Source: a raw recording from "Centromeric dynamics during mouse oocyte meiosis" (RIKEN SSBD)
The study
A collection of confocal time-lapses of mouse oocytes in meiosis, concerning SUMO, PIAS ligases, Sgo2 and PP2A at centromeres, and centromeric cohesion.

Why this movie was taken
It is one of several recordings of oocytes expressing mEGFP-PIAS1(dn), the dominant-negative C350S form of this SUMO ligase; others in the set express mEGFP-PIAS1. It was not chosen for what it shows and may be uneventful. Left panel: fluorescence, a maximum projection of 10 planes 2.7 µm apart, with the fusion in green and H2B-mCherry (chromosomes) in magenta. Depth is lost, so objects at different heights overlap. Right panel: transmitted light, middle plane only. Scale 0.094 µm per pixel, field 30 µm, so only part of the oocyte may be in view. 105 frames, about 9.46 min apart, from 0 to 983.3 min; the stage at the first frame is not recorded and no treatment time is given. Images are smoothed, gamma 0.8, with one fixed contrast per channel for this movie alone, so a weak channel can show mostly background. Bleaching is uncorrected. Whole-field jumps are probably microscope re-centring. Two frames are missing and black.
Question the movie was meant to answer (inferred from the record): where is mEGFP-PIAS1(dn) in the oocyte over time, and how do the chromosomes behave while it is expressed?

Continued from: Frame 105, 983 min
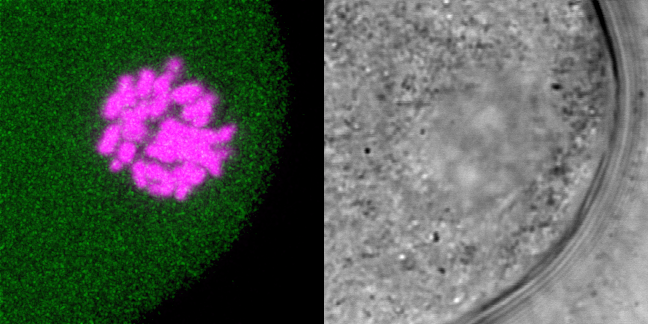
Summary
A mouse oocyte resumes meiosis, discards half its homologues into a polar body, then holds in a metaphase II-like state. Its nucleolus shrinks between 19 and 28 min as the germinal vesicle begins to leak, and breakdown is complete by 38 min, probably driven by CDK1, releasing mEGFP-PIAS1(dn) to disperse. Compact bivalents spread around an open centre by 66 min, probably on a microtubule ball. Many then stretch along a shared axis by 189 min, implying a bipolar spindle. Congression is slow: the spindle rocks, bivalents still spread loosely at 350 min, and the last outlier joins by 369–378 min, before a broad belt forms by 416 min. Homologues separate between 425 and 444 min, presumably through APC/C and separase, and the furrow separates the polar body by about 454–473 min. Without a visible interphase nucleus, chromosomes packed in the oocyte form a new band by 596 min. The polar body ruptures between 652 and 662 min, losing its soluble fusion at once. The oocyte's plate rocks beneath the cortex, and no anaphase II is evident by 983 min; the final rosette is probably a plate seen nearly face-on.

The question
The movie answers partly. mEGFP-PIAS1(dn) is concentrated in the nucleus, weaker over the nucleolus, at 0–19 min, is leaking by 28 min and is dispersed by 38 min. Afterwards its cytoplasmic signal climbs about fivefold by the end, yet it is never stronger over chromosomes than around them: slightly weaker in meiosis I and equal in meiosis II. No midzone enrichment appears. Two other mEGFP-PIAS1(dn) oocytes of the set likewise lack it. In contrast, in two mEGFP-PIAS1 oocytes the fusion becomes visibly concentrated on chromosomes around the first division and later, so a chromosomal pool can be seen in such recordings. This suggests that the mutant binds chromosomes less, although the fusions began at very different nuclear levels and the displays are scaled separately. A small centromeric pool could still be missed, and no centromere marker is present. Chromosomes condense, congress, separate as homologues (425–444 min) and gather again for meiosis II (596 min), so expression does not prevent these steps. Crowding hides individual sister pairs, and effects on timing, accuracy or cohesion cannot be assigned from so few oocytes.

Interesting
1. The outlying bivalent approaches to about 6 µm at 255 and 293 min, is back at 8–9 µm by 303 min and joins only by 369–378 min, with anaphase about an hour later. Its attachments may be repeatedly corrected, with the checkpoint delaying anaphase. The movement is fairly certain, its cause is not. Kinetochore, microtubule and Mad2 imaging, compared with mEGFP-PIAS1 and uninjected oocytes, would test this.

2. Diffuse cytoplasmic mEGFP-PIAS1(dn) rises steadily from 38 min, about fivefold by 983 min, despite uncorrected bleaching. Other oocytes of the set, with either fusion, also brighten, so this is not peculiar to the mutant. Continued translation is the simplest cause; the spindle's move toward the surface may add to the rise before anaphase, but not to that during the steady metaphase II view. Confidence in the rise is high, in its cause moderate. Cycloheximide and uninjected controls would help.

3. The polar body loses its fusion signal within one interval at 652–662 min and its outline fades, while its chromatin persists and disappears only by about 851 min. Membrane rupture is very likely; polar bodies are destined to degenerate (PMC3179692), so a role for the mutant is not implied. Before that its chromosomes opened into a partial ring and then a dim strip without a nucleus importing the fusion. A membrane-impermeant dye and a lamin marker would time rupture and show whether any envelope forms.

